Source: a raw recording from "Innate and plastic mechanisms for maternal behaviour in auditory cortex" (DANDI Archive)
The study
Mouse pups away from the nest emit ultrasonic distress calls, and virgin females can learn to retrieve them while co-housed with a mother and litter. The authors imaged calcium in excitatory or inhibitory neurons of female auditory cortex during tones, recorded pup calls and altered calls, asking how much of the sensitivity to calls is innate and how experience with pups and oxytocin shape it.

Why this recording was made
It is one of many, a baseline from a pup-naive virgin before co-housing; the mouse was later tested for retrieval every 12 hours. Pitch-shifted versions of a pup call were played. The session label suggests call 71b (listed as prototypical) with shifts of 3, 6 and 9, probably semitones. Sound times are not stored. One grey panel shows in vivo two-photon imaging of a calcium indicator (type not recorded) in excitatory neurons; a cell brightens as calcium rises with firing. The clip is an excerpt (raw frames 467-700 of 980) of 59.14 s, about 0.26 s per frame. A 3-frame running mean (0.8 s) and slight smoothing blur fast events. Contrast is fixed; motion and bleaching are uncorrected. Scale is not recorded; the picture may be rotated or mirrored. The clip was not chosen for its content and may be uneventful.

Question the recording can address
Do cells in this field change brightness during the clip, and if so which, when and for how long? Without sound times, changes cannot be assigned to a call.

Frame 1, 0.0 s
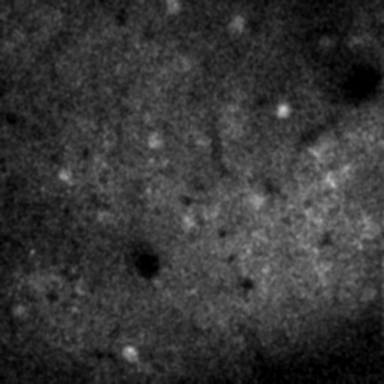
Excitatory neurons of the auditory cortex sit here in a felt of their own dendrites and axons, threaded by blood vessels. When such a neuron fires, calcium enters through voltage-gated channels and binds the indicator, so its cell body brightens within a fraction of a second and then fades over a second or so as pumps clear the calcium and the indicator releases it. In other work, excitatory cells in superficial auditory cortex respond sparsely and unreliably to sound, with inhibitory neurons limiting how many fire. The recording probes how this network, in a female with no pup experience, handles a pup call and its pitch-shifted versions, before co-housing can change its tuning.

At this moment most of the population appears to be at low calcium: only a handful of compact cell bodies stand out, while a diffuse glow from neuropil fills the tissue between them. That glow is stronger on one side, which could reflect denser labelling or better focus as much as activity. The large dark round gaps are probably vessels cut across, and the smaller ones may be capillaries or unlabelled cells. One frame cannot show whether the bright cells are firing or simply hold more indicator; whether they fade will help decide.

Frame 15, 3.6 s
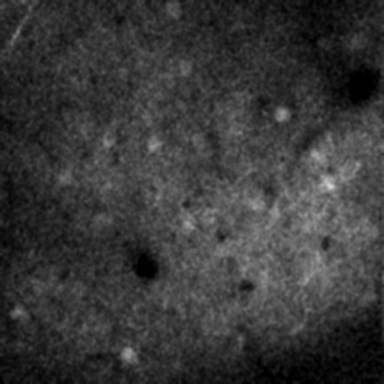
One excitatory neuron in the brighter part of the tissue probably fired a short burst. By 1.3 s its cell body had brightened sharply, with thin processes visible on either side, and by 2.3 s it was back near its starting level. That rise and fade over about a second fits calcium entering with spikes and then being cleared. The lit processes could be dendrites invaded by back-propagating spikes, as known from other work. A second cell, just beyond the cleft from the large vessel, rose from about 2.6 s to a peak near 3.3 s, so these two did not peak together.

The compact neuron near the large vessel is probably clearing calcium left from firing before the clip: it fades steadily from the first frame and has lost about a third of its signal by 3.1 s, while the tissue holds its position. A cell on the opposite, dimmer side also lost some brightness. Around 3.3 to 3.6 s the tissue shifted slightly, fine processes appeared and some small gaps changed. The fade and the second cell's rise both began before this, so a focus change can explain only their last part. The bright cell at the field's lower edge stayed visible throughout, which suggests high resting indicator signal more than a single brief event.

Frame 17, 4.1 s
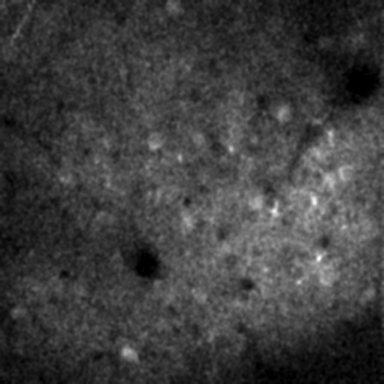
The dendrites and axons of this patch of cortex are probably taking in calcium together. Between 3.6 and 4.1 s the neuropil glow strengthens across the whole field, by about 12% in the brighter tissue and about 5% on the dimmer side. Several bright points, much smaller than cell bodies, emerge by 3.8 s and sharpen or multiply by 4.1 s, mostly in the brighter tissue. They may be active dendrites cut across, and one short, tapered profile may be a dendrite with part of its base. A pale rounded cell beside the lowest bright point more than doubles its signal as well. In visual cortex, neuropil calcium reflects many axons and dendrites at once and is coherent across a field of this kind (PMC5519560), which fits shared input here.

Movement adds to the picture, because the tissue shifted around 3.6 s, the dark cleft leading from the large vessel lengthens, some small gaps fade and the fine processes seen at 3.6 s weaken. By 4.1 s, however, the tissue is back in register and the larger gaps keep their contrast while the glow still grows, so a depth change alone is a poor explanation. Whether a sound drove this rise cannot be told. The cell just beyond the cleft, bright at 3.3 s, is already fading.

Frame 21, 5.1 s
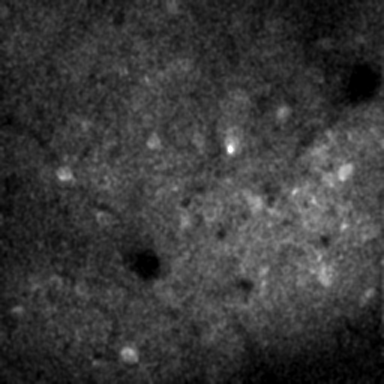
The shared calcium rise in the neuropil peaks near 4.4 s and has largely been cleared by 5.1 s. At its peak the glow is about 9% above its 3.6 s level across the field and about 14% above it in the brighter tissue, while the tissue stays in register and the larger gaps keep their contrast. The bright points overlap with this rise without sharing one exact time course: several peak around 4.4 to 4.6 s and fade by 5.1 s, but the one between the two large vessels peaks near 4.9 s and stays bright, with a paler rounded profile around it. That fits a common input that different processes follow for different lengths of time. Some small gaps vanish, the cleft shortens and the fine process far from it fades, so slight movement contributes too.

Some cell bodies join in. In the brighter tissue a cell with a ring-like outline fills in to about three times its 3.6 s signal by 4.9 s, and the pale rounded cell reaches more than three times its own, so calcium entry is a better reading than refocusing alone. A neuron on the dimmer side starts later, brightening abruptly between 4.9 and 5.1 s, after the neuropil peak, as a burst would produce. Their decay will help confirm this.

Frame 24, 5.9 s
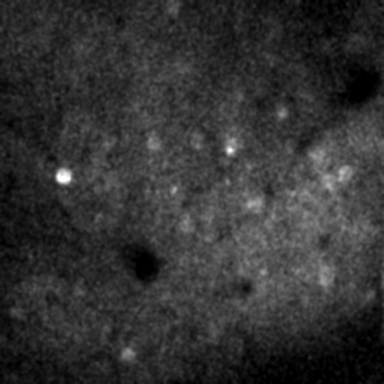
The excitatory neuron on the dimmer side is now the strongest firing candidate so far. Its cell body keeps brightening through 5.4 s and is brightest at 5.6 to 5.9 s, with no fade yet, as expected if spikes keep bringing calcium in faster than it is cleared. The 0.8 s averaging stretches the rise, so it gives little hint of the burst's length. Meanwhile the neuropil falls from its peak to below its earlier level, so this burst is not part of a rise across the field, though it follows one by about a second.

The tissue shifts again from about 5.6 s, because several unlabelled gaps fade. The bright cell also changes from an irregular to a round, filled profile, so better focus could account for a little of its gain, and a decay in a stable plane would strengthen the case for firing.

The ring-outlined cell in the brighter tissue and the point between the large vessels both lose about a fifth of their signal, as clearance after the shared rise would produce, with the movement possibly adding to it. The lower-edge cell dims and looks smaller, probably leaving focus.

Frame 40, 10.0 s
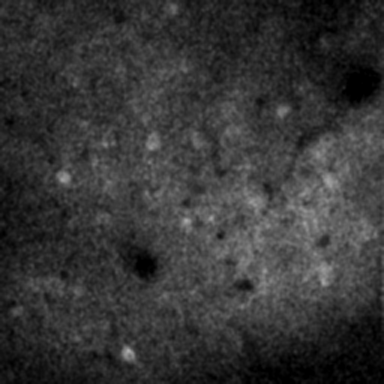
The excitatory neuron on the dimmer side is now clearing calcium after what was probably a burst of spikes. Its cell body drops most between 5.9 and 6.7 s, then fades more slowly until about 9 s, and at 10.0 s remains faintly visible in the same place. Small unlabelled gaps return by 6.7 s, so refocusing may contribute to the first drop. Most gaps then hold their positions, so the later fade is better explained by falling calcium, which strengthens the case for firing. A tail of seconds outlasts the averaging, and could reflect continued sparse spikes, a large calcium load or a slow indicator.

The bright point between the large vessels fades smoothly, with a time constant of roughly 1.5 s, and is lost by about 7.9 s. Much of that fade comes after the gaps have returned and steadied, so calcium draining from an active process explains it better than leaving focus. In the brighter tissue, the ring-like cell and a neighbour fade over several seconds, probably as calcium declines. The lower-edge cell regains a compact, elongated profile, probably through refocusing. No new strong firing event is evident.

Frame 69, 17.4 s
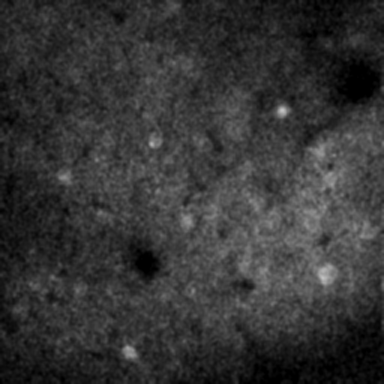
One excitatory neuron near the large vessel gives the strongest and best-supported firing event so far. Between 10.0 and 11.3 s its faint cell body brightens far above every other cell, as a burst of spikes letting in a large calcium load would produce. It stays near the display limit, which hides its true peak, until about 13 s, then fades steadily, losing half its signal in about 4.6 s, and at 17.4 s is still brighter than at the start. Neighbouring cells and neuropil show no matching rise and most gaps hold their places, so focus cannot explain it. A decay this long suggests that spiking continued, or that a large load is slow to clear.

Such isolated activity fits the sparse firing known from other work.

The deep neuron in the brighter tissue, the pale rounded cell that rose near 4 s, probably fires as well. Its signal nearly doubles between 13.6 and 14.3 s, and a short process lights beside it, while the neighbouring gap keeps its place. The process is lost by about 15 s but the cell body keeps most of its gain. This step comes about 10 s after its first one. The dimmer-side neuron finishes clearing calcium by about 11.3 s and later regains a little brightness.

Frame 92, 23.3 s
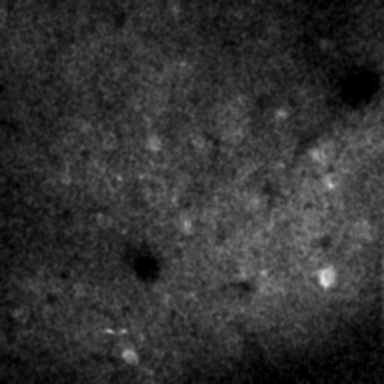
A second excitatory neuron, deep in the brighter tissue, now probably takes in calcium as it fires, while the one near the large vessel keeps clearing its load. The deep cell changes little until about 20.5 s, then brightens to a peak near 22.3 s and stays bright at 23.3 s. The gap beside it holds its place through the rise and the neuropil shows no matching gain, so firing is better supported than when it first filled in. The vessel-side cell is only faintly bright by 23.3 s, over ten seconds after its rise began.

A point far smaller than a cell body appears between the vessels by 19.5 s and has nearly gone by 22.3 s. Local calcium entry in a dendrite or axon is possible, but so is a process crossing focus. The two short bright segments above the lower-edge cell appear only at 23.3 s, as the tissue shifts slightly, so movement may have brought a dendrite into view. The compact dimmer-side cell fades further.

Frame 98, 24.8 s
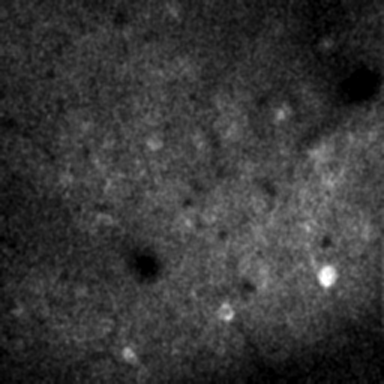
The excitatory neuron deep in the brighter tissue is probably still firing, adding calcium faster than it clears it. Its cell body brightens from about 23.8 s and nears the display limit by 24.8 s, so the 22.3 s peak noted earlier was not its maximum. Nearby gaps sharpen by about 24.1 s, so better focus may contribute. A faint process beside it at 24.8 s could be a proximal dendrite filling with calcium or entering focus.

A second neuron, between this cell and the lower-edge one, goes from barely visible at 24.6 s to a clear ring at 24.8 s. The ring suggests indicator in the cytoplasm around a darker nucleus. Most nearby gaps hold their places over that step, so a new burst is likely, but its decay must confirm this.

The paired segments above the lower-edge cell fade from about 24.1 s and are nearly gone by 24.6 s. As gaps change too, a dendrite leaving focus remains plausible, though falling calcium could contribute.

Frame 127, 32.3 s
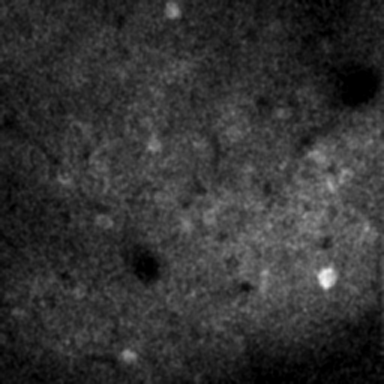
The ring-shaped excitatory neuron has now completed a firing event: it brightens to a peak near 25.6 s, has lost much of its signal by 27.4 s and is almost gone by 29.7 s. The nearby gaps stay in place, so calcium entry and clearance explain this better than focus. At its peak the signal extends into a tapered tip, perhaps the base of a dendrite.

A different neuron, at the field's edge far from this one, then brightens from about 28 s with a process attached, peaks near 29.4 s and fades but remains visible at 32.3 s. A burst is likely, though slight movement could alter how much of it is imaged. In the brighter tissue the ring-outlined cell that rose near 5 s brightens again, from about 29 s to a peak near 30.5 s, and has lost half of that by 32.3 s. These staggered peaks argue against one synchronous network event.

The deep neuron partly clears its load, losing nearly 40% of its signal between 25.3 and 30.2 s, then regains most of it by about 31.7 s. So it is not simply holding one slowly clearing load: renewed firing is likely, although the body stays bright throughout. The vessel-side cell fades further. Fine segments at 31.0 s are gone by 32.3 s, and could be active processes or brief focus shifts.

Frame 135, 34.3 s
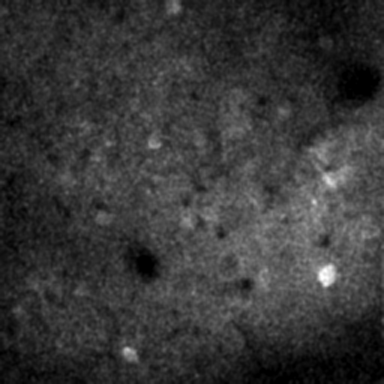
A neuron or proximal dendrite in the brighter tissue, just beyond the cleft from the large vessel, has probably had a brief calcium rise. Only a faint short streak until 32.5 s, it is bright by 33.0 s, with a tapered base and a thin process running toward the cleft. It stays bright to about 33.5 s, then is clearly fading by 34.1 s, with the process dimming alongside. Base and process changing together fits spikes invading a dendrite.

Focus is a real rival, because distant cells on the dimmer side blur from 33.0 to 33.5 s and partly return by 34.1 s, matching the event's timing. Nearby gaps largely hold their places, though, so movement may have exposed the process while calcium added brightness.

The deep neuron stays close to its earlier brightness with no decay, consistent with continued firing or slow clearance. The far edge cell fades a little further as the tissue shifts slightly, so its loss may not all be calcium.

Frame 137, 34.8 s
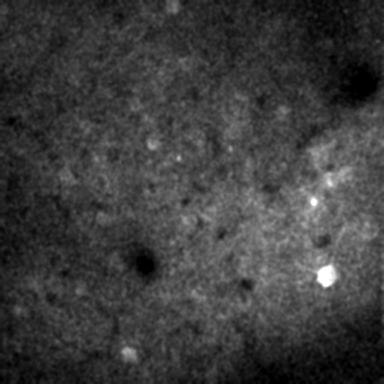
A second shared calcium rise is building in the neuropil, resembling the one near 4.4 s. The glow strengthens in all parts of the field between 34.3 and 34.8 s, by about 10% in the brighter tissue and less elsewhere, while the tissue stays in register and most gaps keep their contrast. A depth shift therefore explains it poorly.

The deep excitatory neuron takes part: its cell body, bright but mottled at 34.3 s, fills in to near the display limit by 34.8 s, which favours renewed firing over slow clearance alone. Faint processes now reach out from it, as calcium filling its proximal dendrites would produce.

A point far smaller than a cell body, between this neuron and the fading base near the cleft, brightens sharply by 34.6 s and stays bright. It lies where one of the points lit at 4.1 to 4.9 s, and another of the earlier points, between the large vessels, returns faintly. The same processes joining both rises fits recurring shared input better than a chance change of plane, though whether the point belongs to the deep neuron cannot be seen. The gap beside the deep neuron widens and the lower-edge cell blurs, so slight movement may add to this. The base near the cleft keeps dimming as calcium is cleared.

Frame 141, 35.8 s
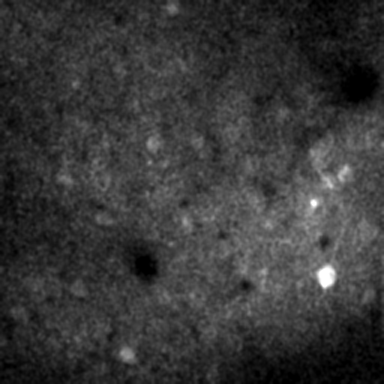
The shared calcium rise peaks near 35.1 s and is about half gone from the neuropil by 35.8 s, a time course of about two seconds like that of the earlier one. At the peak the brighter tissue glows nearly 20% above its level at 32 to 33 s. The deep excitatory neuron keeps its high calcium load, its cell body staying near the display limit for the full second, so continued firing and slow clearance cannot be told apart.

The processes on the deep neuron's flank fade by about 35.3 s while the body does not, as thin dendrites clearing calcium faster than the soma would do. A different thin process appears beyond the gap, and the gap itself narrows back to a compact profile, so a small change of plane may contribute. The small bright point near the cleft peaks at about 35.3 to 35.6 s and only shrinks slightly at 35.8 s, outlasting the neuropil peak, probably because calcium in that process stays raised for longer.

The ring-outlined cell beside the fading base, active near 5 and 30 s, brightens again to a peak near 35.6 s, lagging the neuropil by about half a second as it did the first time. A thin oblique process by the base sharpens too, which could be refocusing.

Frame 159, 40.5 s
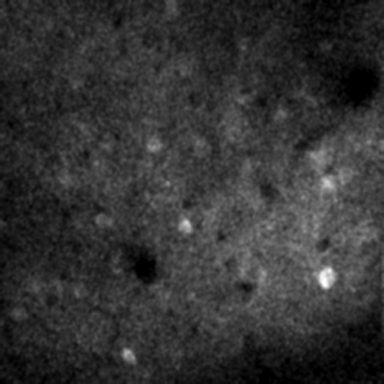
A small excitatory neuron in mid-field, nearest the vessel on the dimmer side, probably fires a short burst. Its cell body is faint at 38.1 s, brighter by 38.9 s, peaks near 39.4 s and is already fading at 40.5 s. Neighbouring gaps largely hold their places and the neuropil shows no matching gain, so calcium entry fits better than focus. A pale cell on the dimmer side, toward the far edge, had a smaller and briefer rise, from 36.9 s to a peak near 37.4 s.

Two short processes appear near the deep neuron by 37.4 s. One is largely lost by 38.1 s, but the other fades in place over about two seconds, as a dendrite or axon clearing calcium might. The base near the cleft brightens again with its process, peaking near 37.9 s, and then both fade over seconds. The tissue is in register at that moment, unlike at the rise near 33 s, so a second calcium rise in the same dendrite or cell is well supported.

The bright point near the cleft fades from 35.8 s and is nearly gone by 36.6 s, as the shared rise ends; calcium clearance fits, though a slight shift near 36.4 s may have hastened the loss. The deep neuron dims by about a fifth and looks mottled by 40.5 s, perhaps beginning to clear its calcium, though refocusing could also do this.

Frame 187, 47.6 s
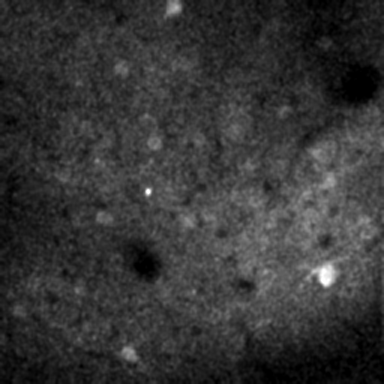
A pale excitatory neuron beside the vessel on the dimmer side fires what is probably a brief, strong burst. Little above the neuropil at 41.7 s, it is bright at 42.8 s, much fainter by 44.0 s and near its starting level by 45.3 s. Neighbouring gaps and neuropil barely change, so calcium entry and clearance fit best. The mid-field cell completes its decay first, supporting its earlier burst.

Several neurons then rise close together between 45.3 and 46.3 s: the one at the far edge, probably the one active near 28 s, the pale cell that rose near 37 s, and the deep neuron, which regains brightness in one step. The tissue returns from a slight shift just then, so movement may sharpen the onsets. The far-edge and pale cells, however, decay slowly afterwards with the tissue in register, which favours calcium and shared input.

A tiny point is visible by 43.5 s, rises in steps and is sharp at 47.6 s. It lies where the point near 20 s lay, so the same dendrite or axon has probably taken in calcium again, although its change from elongated to compact during the shift suggests focus contributes. The deep neuron's flanking processes appear from about 47.1 s and are clear at 47.6 s, when two pale cells also sharpen into rings, so refocusing probably contributes there.

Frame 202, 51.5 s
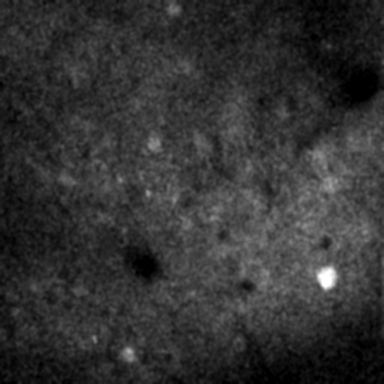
The excitatory neuron deep in the brighter tissue still holds a high calcium load, more than 25 s after it brightened, so firing has probably continued. Its processes fade by 48.9 s and are gone by 49.7 s, while the body becomes rounder and fuller. Thin dendrites can clear calcium faster than the soma, as known from other work, but the body's change in outline suggests the plane has moved off the dendrites and into a wider part of the cell.

The neuron at the far edge dims gradually from about 48.9 s, as clearance after its second event would predict, though drift could contribute. The tiny point stays bright to 48.9 s, then shrinks in place and is only faint by 51.5 s. Most nearby gaps persist during the early part of this decline, so falling calcium in a process is plausible. By 51.5 s, however, the tissue has shifted, a gap near mid-field has blurred and other faint points appear, so focus contributes to the final loss. No new burst is clear.

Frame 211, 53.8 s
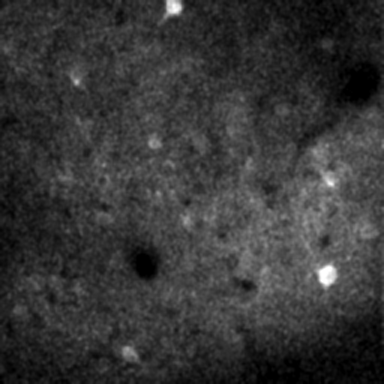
The excitatory neuron at the far edge has probably begun another, stronger burst. Its body barely changes until 53.3 s, then by 53.8 s nears the display limit and shows a short process, as calcium entering soma and proximal dendrite would produce. A depth change could add to this, but other cells show no comparable gain at that step; the decay is not yet visible.

About a second earlier, the base near the cleft and its thin process brighten together by 52.7 s, peak near 53.0 s and are fading by 53.8 s. This repeats the pattern near 33 and 38 s, supporting recurrent calcium entry in one dendrite or cell. A compact spot with a paler halo on the dimmer side follows nearly the same course. Shared input is possible, but small gaps sharpen as both appear, so one refocusing may have helped reveal them.

The deep neuron remains loaded with calcium. The faint points seen around 51.5 s are mostly lost by 52.2 s, favouring a brief focus shift.

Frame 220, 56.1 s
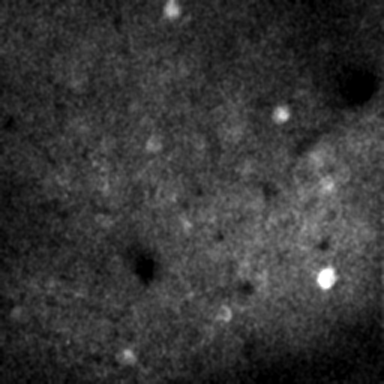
Two excitatory neurons now probably fire in close succession. The ring-shaped cell between the deep neuron and the lower-edge cell, probably the one active near 25 s, is clear by 55.3 s and already weakening by 56.1 s. The cell beside the cleft from the large vessel, probably the one that fired near 10 s, is only faint at 55.3 s but bright and filled by 55.8 s. Its strong, local rise without a matching neuropil gain favours calcium entry. The close timing could mean shared input, but the onsets differ. The tissue also shifts slightly and some gaps sharpen or blur, so focus may contribute, especially for the ring.

The far-edge neuron fades, most clearly after 54.8 s, and its process is lost by 55.8 s, supporting its burst, though movement could hasten the process's loss. The base near the cleft and the compact dimmer-side spot also decline, as clearance predicts. The deep neuron stays at the display limit, so any further calcium rise there is hidden.

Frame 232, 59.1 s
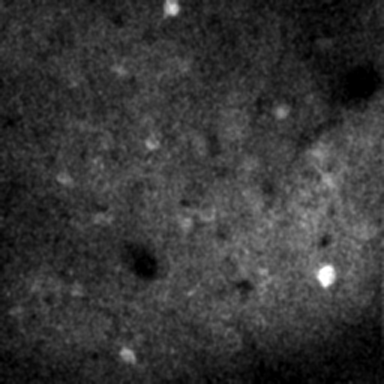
The excitatory neuron beside the cleft from the large vessel is now clearing calcium after its second burst. Its cell body holds until about 56.6 s, then dims steadily and is only modestly bright by 59.1 s, while the cleft and most gaps keep their places. This fade is much quicker than after its event near 10 s, suggesting shorter firing or a smaller load.

The ring-shaped cell is almost gone by 56.6 s and lost by 57.1 s. Its brief appearance was probably calcium, though a focus change may have hastened the loss. The far-edge neuron brightens again by about 57.6 s and stays bright, perhaps through renewed firing, but at the border slight movement could also do this.

The base near the cleft brightens slightly at 58.1 s, and its process is clear at 58.6 s. As a mid-field gap blurs then, and several pale cells sharpen by 59.1 s, refocusing probably contributes.

The deep neuron remains at the display limit to the end, over 34 s after brightening, so sustained firing remains likely but unproven.

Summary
Excitatory neurons of auditory cortex take in calcium when they spike, and pumps then clear it, so each cell body's brightness is a delayed trace of its firing. Here most cells stayed dim while a few brightened at different times, as expected of a sparsely active network. Twice, near 4.4 and 35.1 s, the neuropil across the whole field also brightened for about two seconds, with some of the same fine processes lighting both times. A dimmer-side neuron peaked near 5.9 s and faded by 10 s. The neuron beside the large vessel rose between 10.0 and 11.3 s, took about ten seconds to fade, and probably fired again near 55.8 s. A deep neuron climbed in steps from about 4 s and stayed bright from about 22 s to the end. Shorter events followed: a ring-shaped cell near 25.6 and 55.6 s, a mid-field cell near 39.4 s and a cell beside the dimmer-side vessel near 43 s. The far-edge cell brightened around 29, 46 and 54 s, and a base with a thin process near the cleft around 3.3, 33, 38 and 53 s. Small shifts of the tissue, clearest near 3.6, 32.5, 45, 52 and 56 s, altered some fine processes.

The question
Yes, for several cells. The clearest are the vessel-side neuron, faint at 10.0 s, near the display limit by 11.3 s and still fading at 17.4 s, and the deep neuron, pale at 10.0 s and bright at 32.3, 47.6 and 59.1 s. The ring-shaped cell (24.6 to 29.7 s), mid-field cell (38.7 to 42 s) and dimmer-side vessel cell (42.2 to 45.3 s) rise and fall within seconds while nearby gaps hold still. The two neuropil rises, 12 to 16% across the field and about 20% in the brighter tissue, occur with the tissue in register, so calcium explains them better than depth shifts. Averaging and display saturation limit timing and peak size. Without sound times, no event can be assigned to a call.

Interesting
First, the two neuropil rises are 30.7 s apart, three times 10.2 s. In recordings from two other pup-naive mice hearing pitch-shifted calls, the whole field tended to brighten every 10.2 s, at the same point of the frame count as here; two recordings with other call sets showed no such rhythm. Here the deep neuron stepped up near 4, 14, 24, 34.5 and 45 s, and the ring-shaped cell rose near 25 and 55 s, on the same rhythm. Regular sound delivery is the likely cause, but the vessel-side event near 10 s, the mid-field cell and others fall off the rhythm, and only logged sound times can confirm it.

Second, the deep neuron stayed bright for over 34 s, although it lost nearly 40% of its signal by 30 s and regained it. Repeated firing on top of slow clearance fits this best; an unhealthy cell with indicator in the nucleus remains possible. Raw intensities, cell-attached recording and a nuclear marker could separate these.

Third, the vessel-side neuron lost half its signal in about 4.6 s after its first event but in about 1.5 s after its second. It may have fired for longer, or loaded more calcium, the first time. I am moderately sure of the difference; spike recording during imaging would test it.

